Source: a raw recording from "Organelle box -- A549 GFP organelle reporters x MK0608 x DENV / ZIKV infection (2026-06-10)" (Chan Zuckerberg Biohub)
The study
Live A549 human lung adenocarcinoma cells carrying one GFP organelle marker and one mCherry virus reporter are imaged with or without dengue or Zika virus, and with MK-0608 (an inhibitor of viral genome replication) or its solvent DMSO.

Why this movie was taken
It is one of 9 fields of uninfected cells given 30 µM MK-0608 (well 04), a drug-only control for the vehicle and Zika-infected wells; fields may overlap and are not independent replicates. Top left: GFP-TOMM20 (mitochondrial outer membrane), maximum projection that may not span the whole cell depth. Top right: label-free phase, one plane. Bottom left: mCherry pAL17, a Zika translocation sensor; from general knowledge, such sensors are anchored in the endoplasmic reticulum and move into the nucleus when cut by viral protease. Bottom right: merge, GFP green, mCherry magenta. Spinning-disk confocal, 0.352 µm per pixel, gamma 0.7, fixed contrast; bright parts can saturate. Only 4 frames, at 0, 6, 12 and 18 h after the first; cells can move, divide or detach unseen between them. No correction for bleaching, drift or focus. Time of drug addition is not stated.

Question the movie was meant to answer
In uninfected cells given MK-0608, do mitochondria, cell shape and number, or the sensor's brightness and location change over 18 h, and how?

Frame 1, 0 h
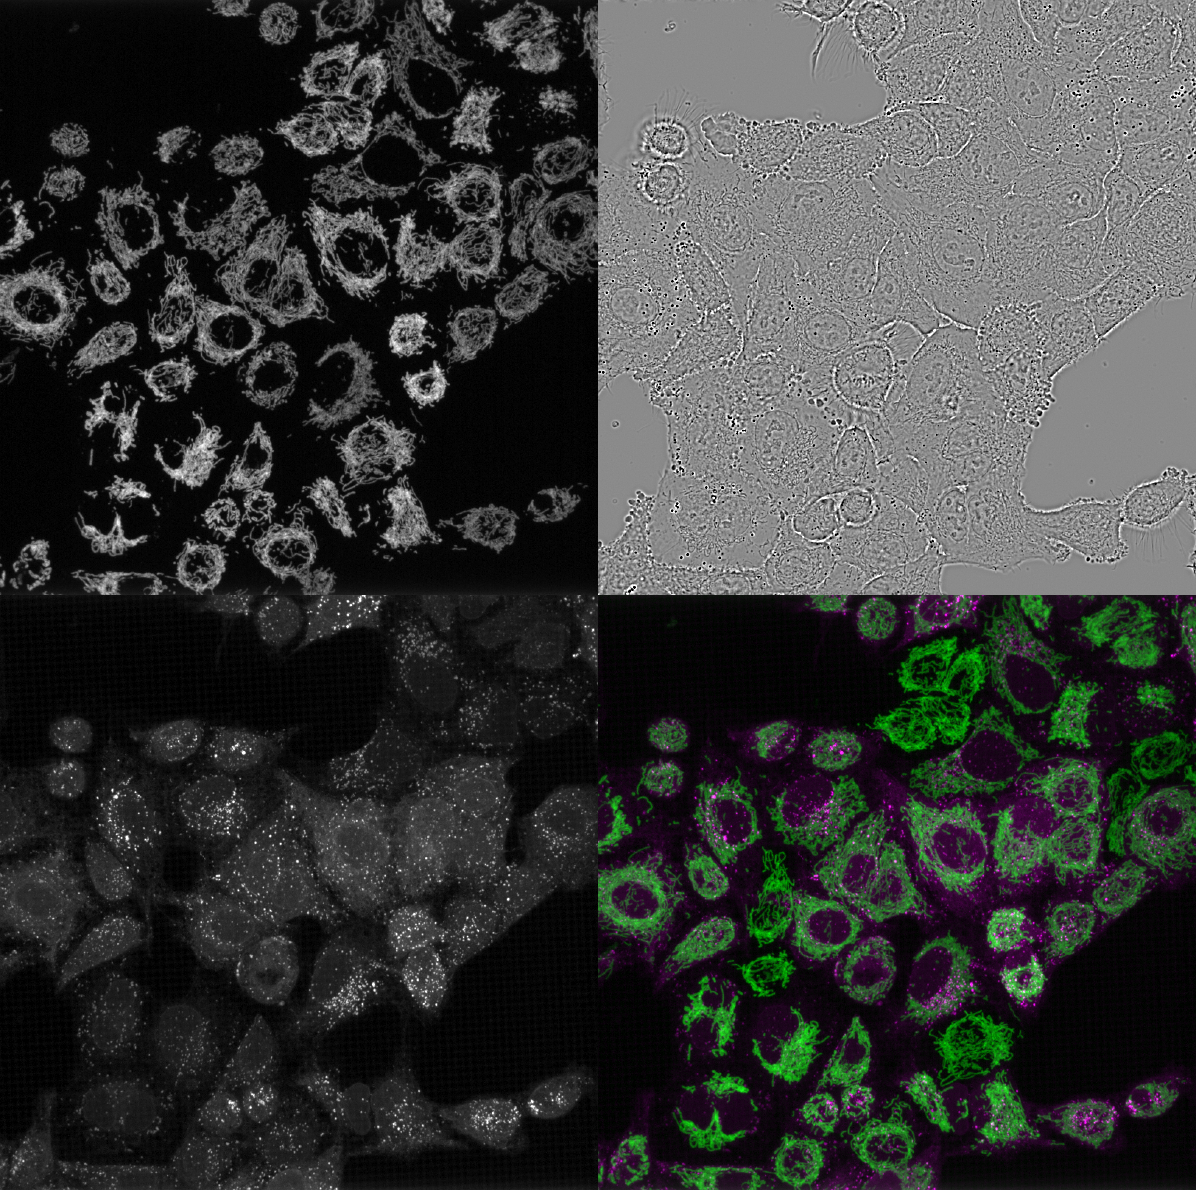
These uninfected A549 cells form a spread, proliferating epithelial sheet with open gaps (cells cover about 83% of the field), and the drug can be judged here without a virus. MK-0608 is an adenosine analogue that cells phosphorylate into a non-obligate chain terminator for viral RNA polymerase. Related 2′-C-methyl nucleotides are also used, poorly, by the mitochondrial RNA polymerase and block it [PMC3499576], so mitochondria are a sensible place to look for off-target harm, although TOMM20, a nuclear-encoded import receptor, reports their shape rather than their respiration.

At this first time point most cells keep long, threadlike mitochondria packed around the nucleus, with few short fragments, so fission is not dominating. Neighbouring cells touch in phase. In the middle of the sheet one large rounded cell is in mitosis, probably metaphase: phase shows a chromosome plate in place of a nucleus, pAL17 is excluded from the plate, and mitochondria ring the spindle. Other rounded cells include two abutting pairs, one deep in the sheet and one at its edge, which could be new daughters; some edge cells trail fine fibres, probably retraction fibres.

The pAL17 sensor varies widely between cells and is nearly absent from some. It gives a diffuse signal plus bright puncta, possibly lysosomes or aggregates, and several nuclei already match or exceed their cytoplasm. With no viral protease present, that signal is background, perhaps uncleaved or partly degraded reporter, or out-of-focus light from above and below. Because the time of dosing is unknown, this frame is not necessarily a pre-drug state.

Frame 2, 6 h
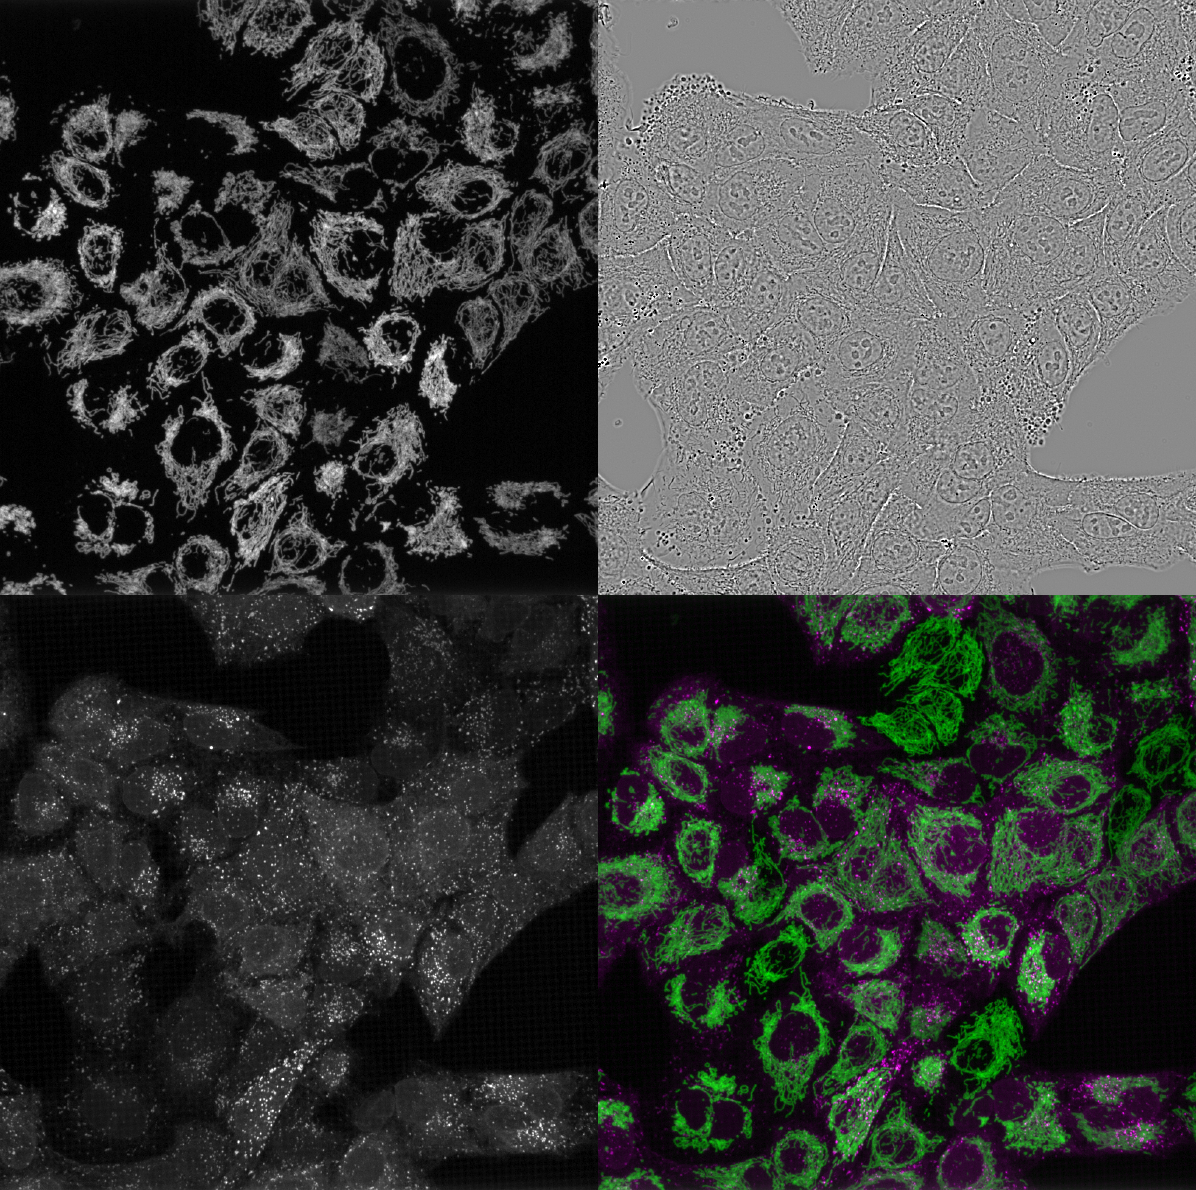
The sheet is still spreading and closing its gaps, covering about 89% of the field against 83% before, so these cells keep their adhesion and motility with MK-0608 present. The metaphase cell has left mitosis: only flat cells with intact nuclei lie around its former place, though its daughters cannot be picked out. The two rounded cells at the free edge are no longer seen, and flat cells with broad, spread margins now occupy that edge and reach further into the gap. The rounded pair deeper in the sheet has also given way to flat neighbours. That weakens the idea that they were detaching. Both pairs may have been daughters respreading after a division, but six hours between frames hides their identity.

Mitochondria remain mostly long threads, opening into looser perinuclear nets as cells flatten. Shorter pieces appear in a few cells, without a sheet-wide shift to fission. This argues against gross structural damage so far, though respiration remains untested.

The pAL17 sensor stays patchy and punctate, with no general move into nuclei. Fewer nuclei now match or exceed their own cytoplasm, roughly a third against over half of those measured before, perhaps because flatter cells stack less signal in the light path.

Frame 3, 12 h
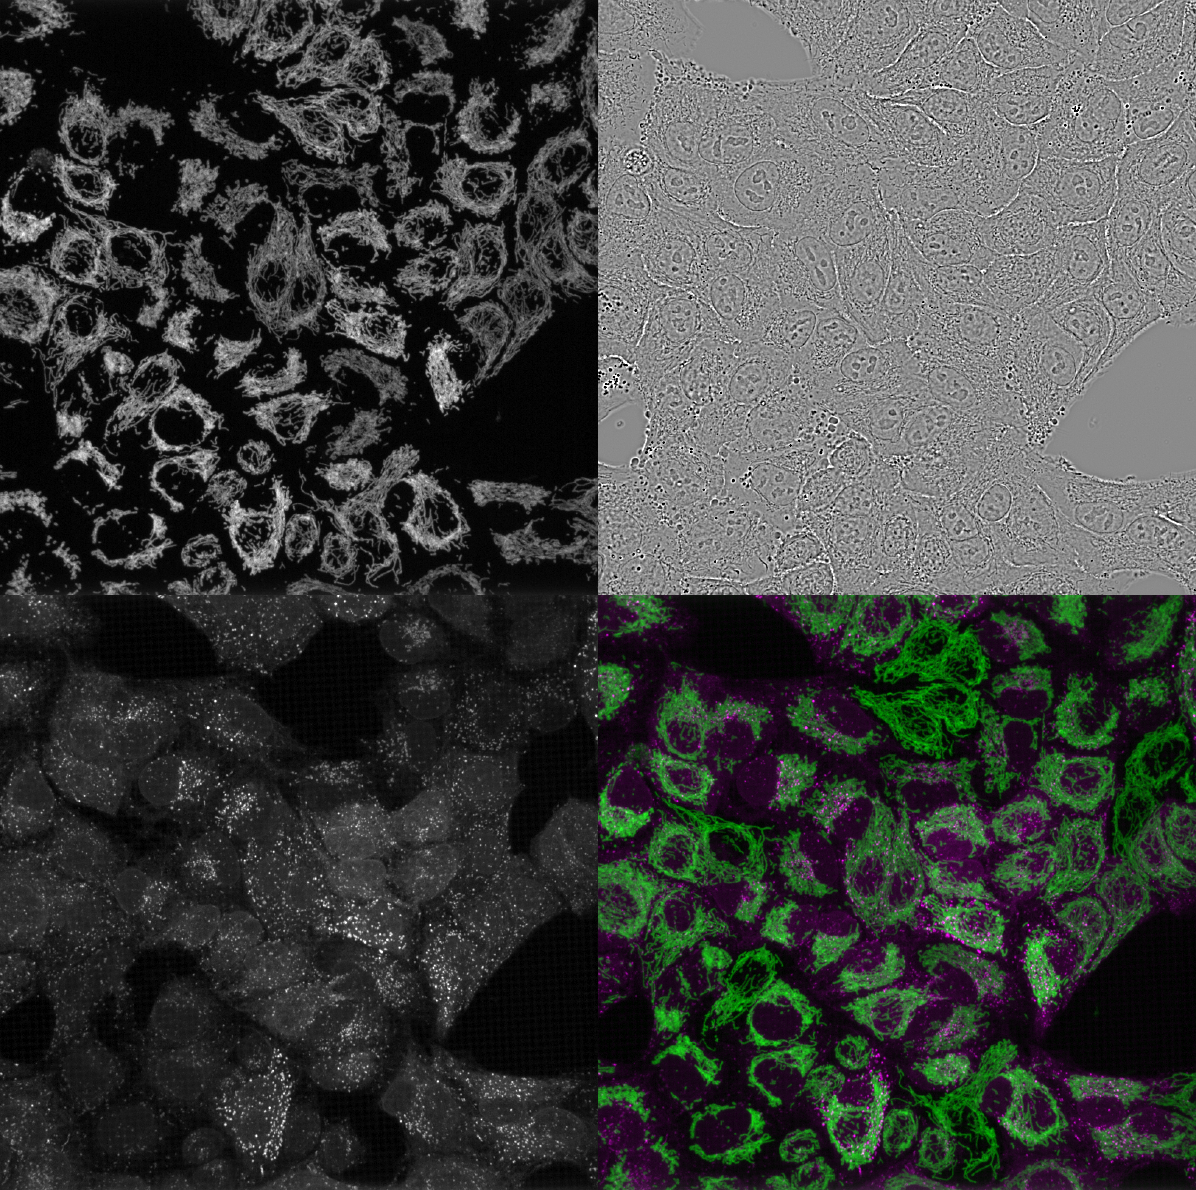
The sheet keeps filling in, now covering about 94% of the field, so these cells still crawl and probably divide with MK-0608 present. Cell margins have advanced into the upper and left gaps, each of which has lost more than half its area, and more modestly into the right one. Toward the lower sheet, several small cells with tight mitochondrial rings now sit close together. They could be recent daughters, though neighbours moving in would look similar and this frame shows no clear mitotic figure.

One rounded, granular body has appeared near the left side of the upper gap, with only a faint TOMM20 haze and no pAL17 of its own. At about 9 µm across it is less than half as wide as the metaphase cell seen at the start, so it is probably a dying cell or a cell remnant lying on the sheet; one such body does not indicate general toxicity.

Mitochondria still range from long networks, including strands drawn out along elongated cells, to shorter pieces in some flat cells. There is no uniform collapse or swelling.

The pAL17 puncta persist. Some nuclei show as smooth discs brighter than their cytoplasm, but across the measured cells the nuclear signal relative to cytoplasm is essentially the same as six hours earlier. Some nuclear signal thus persists without virus, and the earlier decline has neither continued nor clearly reversed.

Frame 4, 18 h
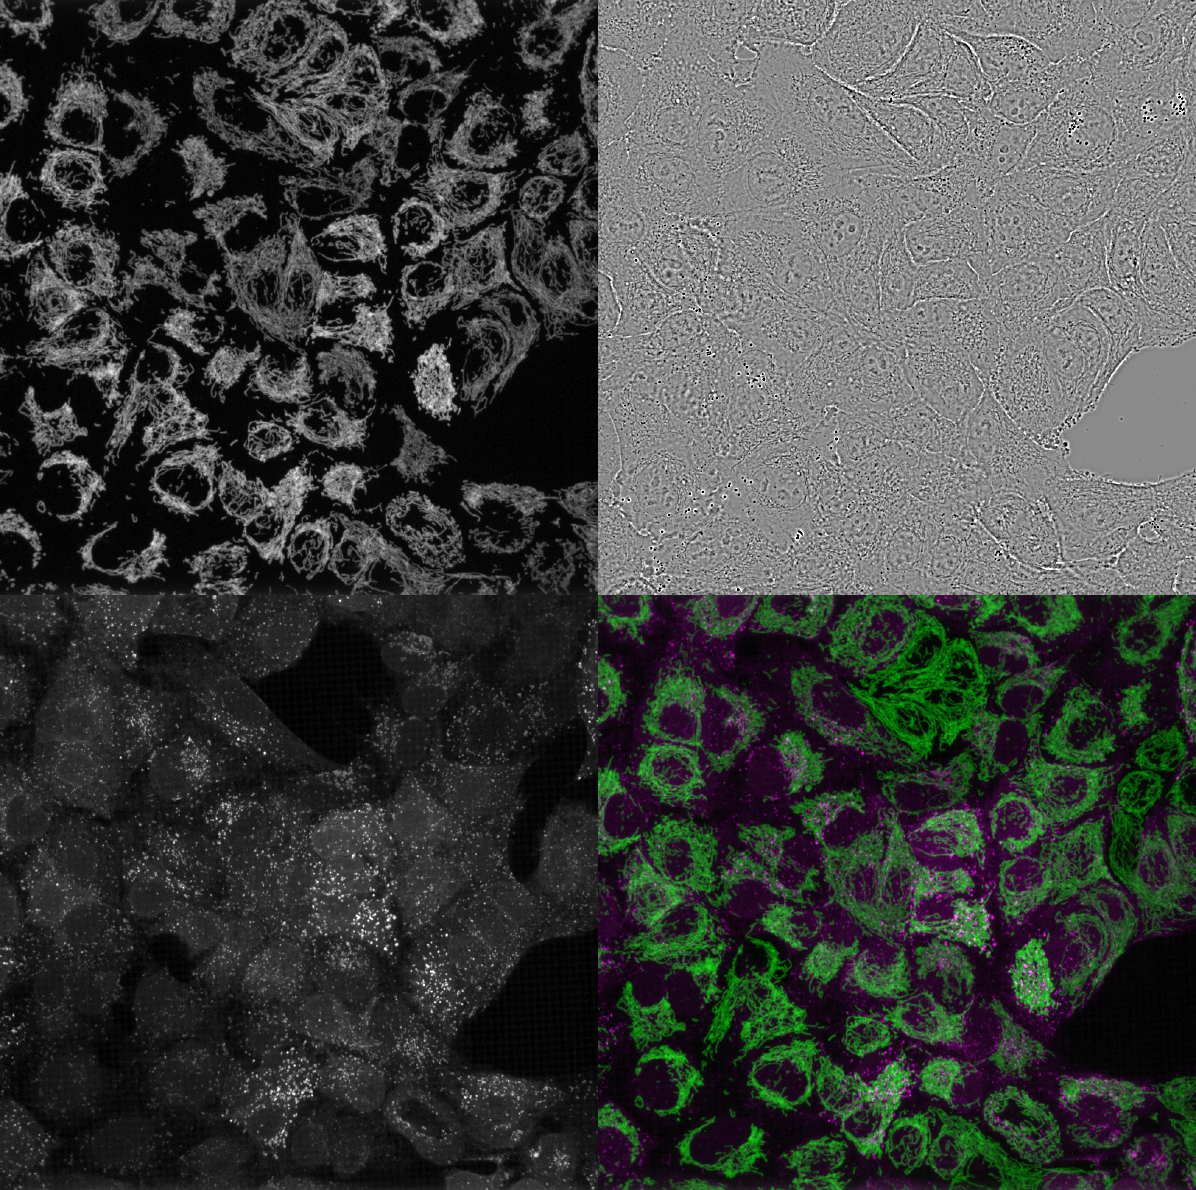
The sheet is now almost closed, covering about 97% of the field, and its cells are still dividing with MK-0608 present. In the lower sheet, below the right gap, a cell that had an interphase nucleus and a mitochondrial network at 12 h is now in mitosis, probably anaphase: its nuclear outline is gone, pAL17 is excluded from an elongated central zone, and its mitochondria are short rods around that zone. Mitochondria are known to fragment in mitosis so that both daughters inherit them [PMC8595210], so these rods need no drug explanation.

Phase shows the left gap filled, the upper one reduced to a small remnant, and the right one narrower. The small ring of mitochondria in the lower sheet has widened, as expected of a young cell respreading, though its own division was not seen. The rounded granular body is gone; its small size makes detachment or engulfment likelier than respreading.

Most mitochondria remain threadlike, but beside the right gap one TOMM20-bright cell, already densely packed before, now holds short pieces and small rings without rounding up. Local stress could explain this; one cell does not establish drug toxicity.

pAL17 puncta remain unevenly shared between cells, much as before, and nuclei are no brighter relative to cytoplasm than at 6 or 12 h. There is no sustained nuclear shift. Only matched vehicle wells can show whether MK-0608 slows growth or alters mitochondria subtly.

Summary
These uninfected A549 cells behave as an adherent, motile, dividing epithelial sheet with MK-0608 present. At 0 h they surround open gaps; several are rounded, and one is in mitosis, probably metaphase. By 6 h flat, interphase cells occupy the former places of those rounded cells. Cells cover about 83, 89, 94 and 97% of the field at 0, 6, 12 and 18 h, leaving mainly the right gap open. Spreading, crawling and division fill the space; a second cell is in mitosis, probably anaphase, at 18 h. One small granular body, probably dying, appears at 12 h and is gone at 18 h.

GFP-TOMM20 shows mainly threadlike mitochondria around nuclei throughout, opening into looser nets as cells flatten. Shorter pieces occur in some cells; at 18 h they mark the mitotic cell, as expected, and one strikingly fragmented interphase-like cell. The pAL17 sensor stays diffuse and punctate, differing greatly between cells. Over half of measured nuclei match or exceed their cytoplasm at 0 h and about a quarter to a third do from 6 h on, with no nuclear shift.

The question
Partly answered. Cells flatten, divide and cover more area from 0 to 18 h, and the field seems to hold more of them; how much is division and how much immigration cannot be counted. Mitochondria keep their overall architecture: the share of TOMM20 signal in short pieces stays near 4%, whereas the same measure nearly doubles (about 5.5 to 10%) in one Zika-infected, vehicle-treated field. Mean pAL17 brightness per covered area rises slightly by 6 h and then holds, and its puncta stay concentrated in a minority of cells throughout. Nuclear signal is about equal to or below cytoplasm here, against roughly four to five times cytoplasm in the brightest nuclei of that Zika field at 18 h, so it is a modest background. Two uninfected vehicle fields likewise close their gaps and keep their mitochondria, so nothing here needs a drug effect. The frames argue against gross toxicity but cannot exclude a subtle one: dosing time is unknown, few fields from single wells were compared, and TOMM20 does not report respiration.

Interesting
1. A group of about four TOMM20-bright cells in the upper sheet stays together, with pAL17 close to the cell-free background, from 0 to 18 h. It could be a clone that lost or silenced the sensor. Similar dark patches occur in uninfected vehicle fields, so the drug is not needed to explain it. Clonality is a guess; sorting sensor-negative cells, then testing for the transgene and its transcript, would decide. Such cells would be missed as infected.

2. The fragmented cell beside the right gap sits where a compact TOMM20-bright cell lay at 6 and 12 h, probably the same one, and carries many pAL17 puncta. Unlike the two mitotic cells, it shows no chromosome plate or central pAL17-free zone, which weakens the mitosis explanation. Local stress is possible; confidence is low. Minute-scale imaging with a membrane-potential dye, against vehicle, would test it.

3. Dark, refractile granules are roughly twice as dense near free edges as deep in the sheet. They look sparser at 18 h, but in the interior too, where the phase image is softer, so a focus change may explain that drop. They may be lipid droplets, macropinosomes or adherent debris; their identity is unknown. Lipid dye and fluorescent dextran uptake would distinguish them.

